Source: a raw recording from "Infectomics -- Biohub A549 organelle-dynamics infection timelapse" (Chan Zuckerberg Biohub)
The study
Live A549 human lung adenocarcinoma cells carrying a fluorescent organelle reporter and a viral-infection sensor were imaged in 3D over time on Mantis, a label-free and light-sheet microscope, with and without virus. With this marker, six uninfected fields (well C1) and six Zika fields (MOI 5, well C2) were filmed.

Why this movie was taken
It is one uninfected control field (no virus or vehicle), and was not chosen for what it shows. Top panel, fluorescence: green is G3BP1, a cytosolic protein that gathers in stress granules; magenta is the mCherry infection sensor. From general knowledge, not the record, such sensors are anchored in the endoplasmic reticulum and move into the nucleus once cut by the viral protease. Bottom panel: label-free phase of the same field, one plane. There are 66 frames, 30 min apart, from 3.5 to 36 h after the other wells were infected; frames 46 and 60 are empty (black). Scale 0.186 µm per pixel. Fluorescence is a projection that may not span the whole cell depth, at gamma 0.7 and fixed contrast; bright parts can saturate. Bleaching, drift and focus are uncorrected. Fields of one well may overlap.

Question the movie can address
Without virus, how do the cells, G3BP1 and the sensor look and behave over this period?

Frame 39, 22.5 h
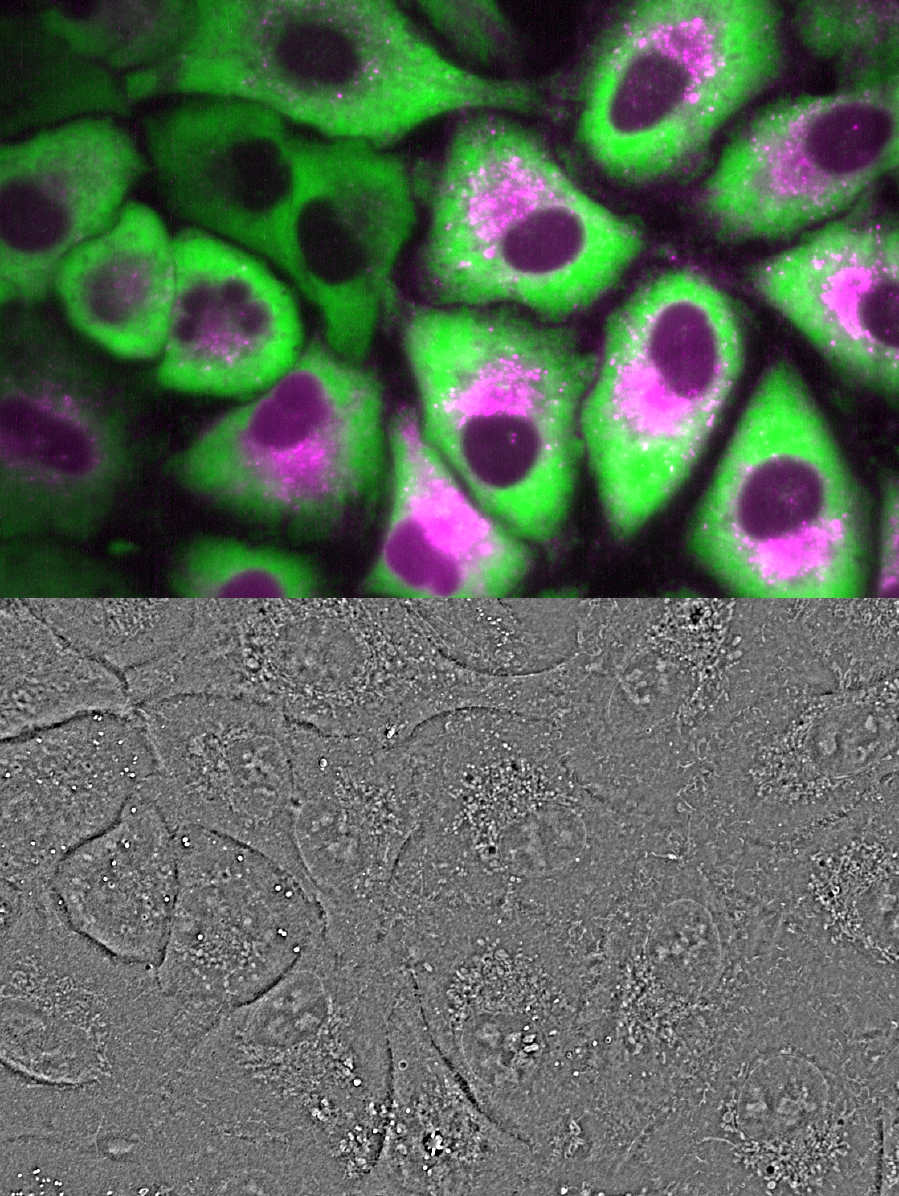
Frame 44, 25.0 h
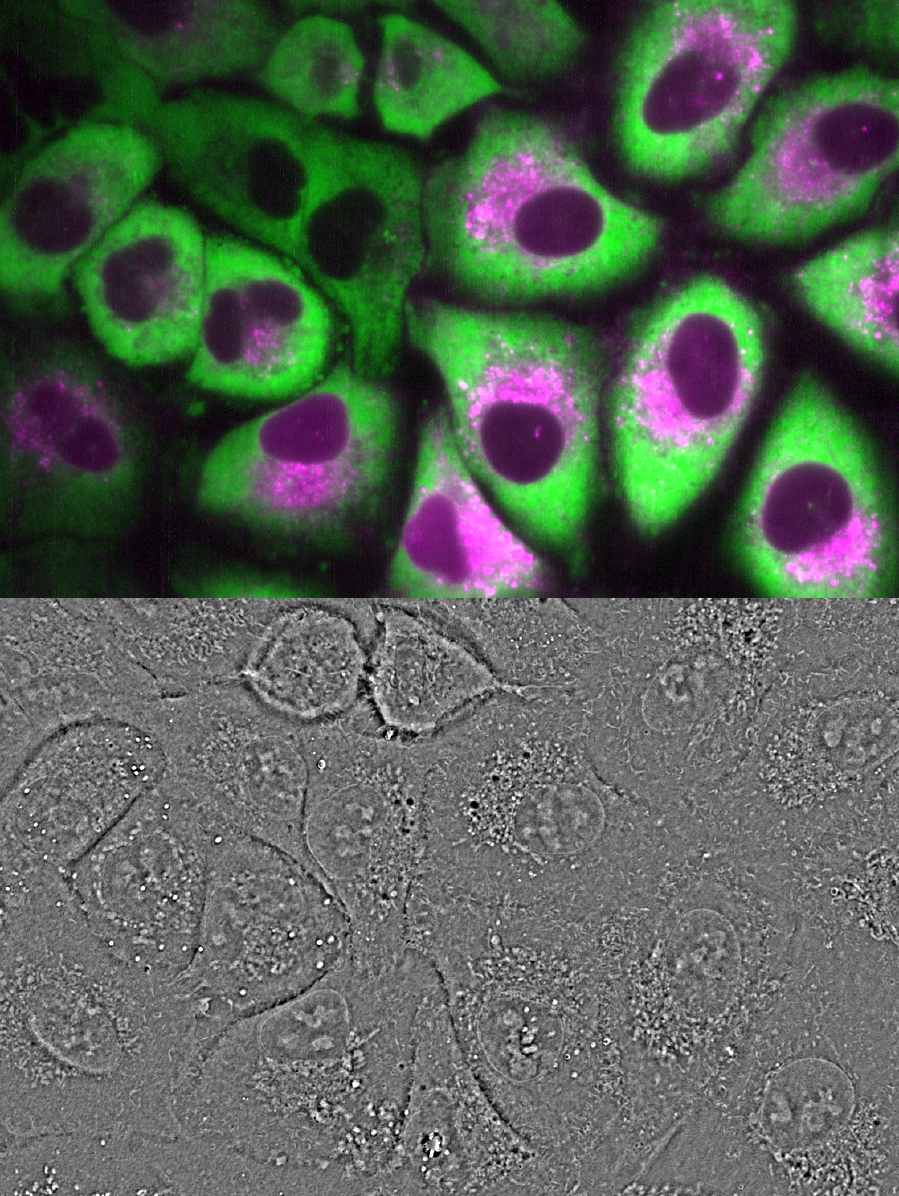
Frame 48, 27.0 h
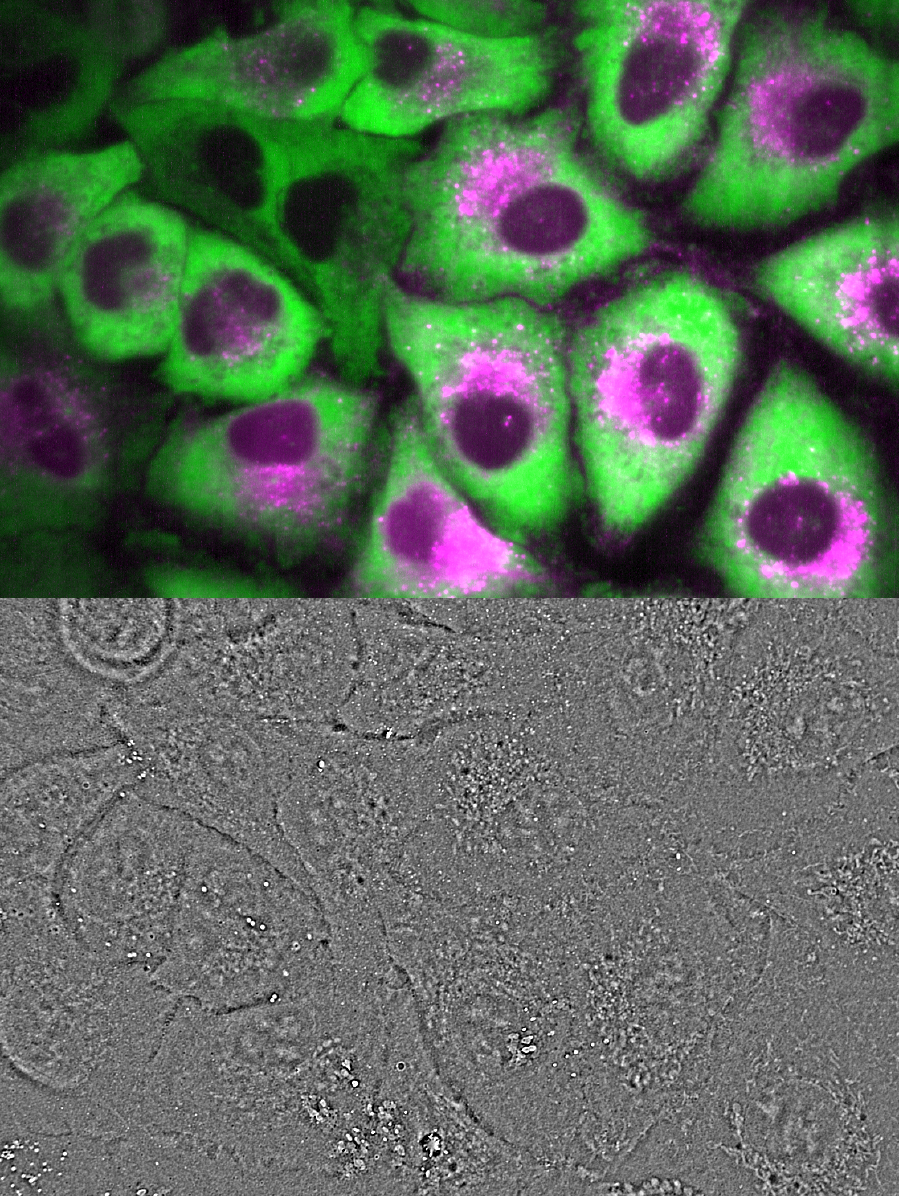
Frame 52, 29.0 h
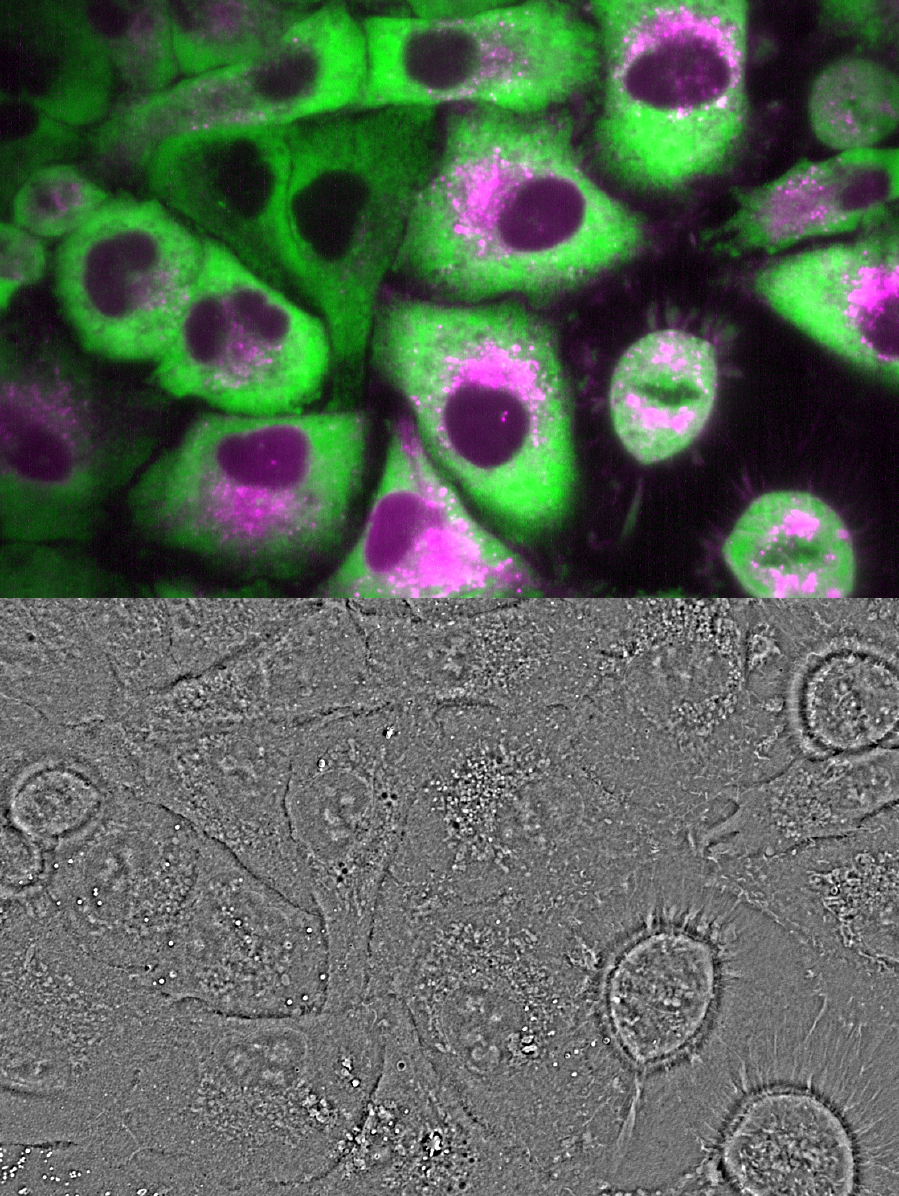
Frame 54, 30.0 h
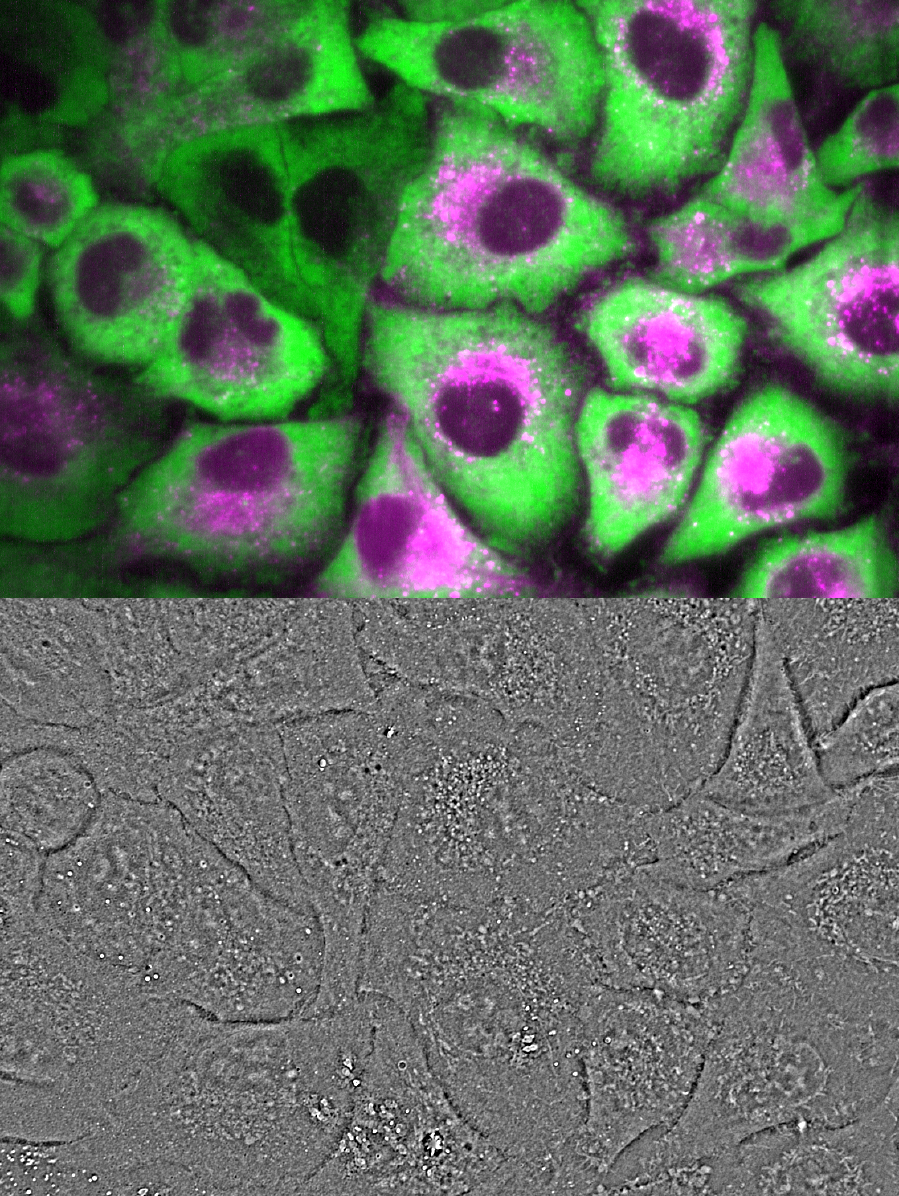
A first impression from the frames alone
A pair of mCherry puncta keeps its place inside one nuclear outline for about 10 h. Two tiny mCherry spots sit close together in the same part of this nucleus in every sampled frame from 21.0 to 31.0 h, while cytoplasmic puncta around it rearrange. A punctum in the spindle-like cell's nucleus also persists from about 10 to 16.5 h as that nucleus shifts and tilts. The notes read nuclear puncta as cytoplasmic organelles lying above or below. That fits the shifting, premitotic puncta, but free organelles would not be expected to keep a fixed position for so long. Sensor in a deep nuclear-envelope invagination, at the inner nuclear membrane, in an intranuclear aggregate, or in an organelle trapped in a surface pocket are possible. This matters because nuclear mCherry is the infection readout.

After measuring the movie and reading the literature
Sensor spots stay parked over one nucleus
In one uninfected lung-cancer cell, two tiny sensor-bright spots kept to the same part of the nucleus's outline for about 13 hours, often with a small patch of a protein normally kept out of the nucleus, which suggests, without proving it, that they sit in a dent or tunnel of cytoplasm rather than being sensor set free inside the nucleus.

What cannot be tested comes first: the movie is a projection without a z-stack, lamin or lysosome marker, so how deep the spots lie and what they are remains inference.

Nuclear mCherry is the infection readout, so a bright nuclear spot in an uninfected control needs explaining. The reader's pair is real. Two spots 1.28 +/- 0.11 µm apart kept to one part of one nucleus from 18.0 to 31.5 h. Both were resolved in 24 of 27 non-empty frames; frame 45 shows only one clearly. The nucleus wandered 8-9 µm, and the pair moved with it (SD 0.5 x 0.8 µm in nuclear coordinates). Under the same linking rule none of 84 cytoplasmic chains passed 7 detections, against 23 and 20 for the pair. Chance overlap and camera faults are therefore unlikely. Projection cannot produce that steady position, but it can make something on the nuclear surface look internal. Frames are 30 min apart, so replacement by a similar spot is not strictly excluded. The pair was lost at mitosis, one event.

G3BP1 gives a clue. It is excluded from this nucleus, but at least one spot had clear G3BP1 excess in 23 of 24 frames, and both did in 14. The roughly threefold value comes from averaging frames. Bleed-through is unlikely, since 314 cytoplasmic puncta lack it. The best reading for this pair is a cytoplasm-connected recess of the nuclear envelope holding sensor-loaded organelles, about 75%; a deep invagination specifically, about 50%.

Evidence on depth is mixed. Other in-nucleus spots almost vanish in frames with little overlying haze, and the pair does not. But brightness is confounded with time and uncorrelated with haze after frame 36; the green excess falls in those frames (1.86x vs 2.61x), and the upper spot nearly disappears at frames 44-45. Those results favour a pocket open to the surface or a groove.

Similar long-lived spots were convincing in 4 of 85 tracked nuclei, across the main and two of three other uninfected fields. Two of the four lack G3BP1 excess, so the explanation is not extended to them. None appeared among 13 nuclei of one Zika field, too few to judge. The spindle-like cell's spot is secure only from 10.5 to 14.5 h.

No paper accompanies the data. Late endosomes in nuclear invaginations, often near nucleoli, are published, and stable invaginations are known. Published live movies last minutes and show movement; only the long retention was not found. Practical point: in these five movies, a nuclear spot alone should not be read as sensor cleavage.

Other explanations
(a) Deep invagination vs shallow surface groove (both inside the 75% above; groove about 25%): not separable in a projection; the weaker green excess in low-haze frames favours a groove or a pocket opening at the surface. (b) Organelles tethered to a flat outer nuclear surface, no recess: about 10%; fits persistence, explains the local G3BP1 patch less well. (c) Intranuclear aggregate or cytoplasm trapped inside when the nucleus re-formed: about 10%; would also move with the nucleus and vanish at mitosis; needs G3BP1 enclosed too for this pair, but fits the two other nuclei without G3BP1 excess. (d) Sensor in inner membrane or an ER tubule with no organelle: about 2%; spots are as compact as cytoplasmic puncta and much brighter than the rim. (e) Free organelles overlying by chance: about 2%; 0 of 84 cytoplasmic chains reached 8. Caveat: the control excluded the crowded perinuclear mass and had only 4.6 puncta per frame. (f) Camera, debris or illumination artefact: under 1%. (g) Cleaved sensor: not supported; no virus, and diffuse nuclear red shows no sustained rise (0.164 at frame 14, 0.174 at frame 57, range 0.133-0.208).

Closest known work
Nearest: PMC5362417 (opened, passages): Rab7 late endosomes in SUN2-lined nuclear envelope invaginations, sometimes at the tip, often close to nucleoli, in about 35-45% of cells, with an ER-lumen marker present. Same: puncta inside the nuclear outline, apparently in a cytoplasmic recess, in cancer cells. Differs: markers prove location there; here none. No many-hour tracking in the passages I read. PMC8363911 (opened): live Rab7 endosomes in such invaginations, filmed 5-10 min, moving; ours stay about 13.5 h, sampled every 30 min, so minute-scale jiggling would be missed. PMC7563309 (opened): review calling that movement dynamic. PMC9243388 (opened): review reporting lamin-tagged double-membrane invaginations highly stable in interphase and contacting nucleoli, so stability of a recess is known. PMC4579783 (opened, abstract passage only): nuclear-envelope-associated endosomes with limited mobility. PMC3931630 (opened): mCherry stays fluorescent in lysosomes. PMC9640912 (opened): ER-anchored dengue reporter; no persistent nuclear puncta in passages read. PMC10415338, PMC13215604: not opened. Left as new: only the hours-long retention of the spots.

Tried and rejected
Phase for depth: one plane, fixed debris at the site, not decisive. First nuclear segmentation included the G3BP1-poor perinuclear area; a second run returned nothing; replaced in a check. Screen-wide, persistent spots carry only slightly more green than brief ones (median z 1.1 vs 0.4; 6% vs 2.5% above 3), and 2 of 4 convincing cases show none, so the G3BP1 link is not a general rule. Brightness-versus-haze correlation null; green excess fell in low-haze frames. The single Zika field with 13 tracked nuclei is too small to claim absence in infection. The screen kept only smooth, G3BP1-bright-cell nuclei followed for at least 10 frames, and split the pair's own chain at frame 45, so 4 of 85 is a rough count.

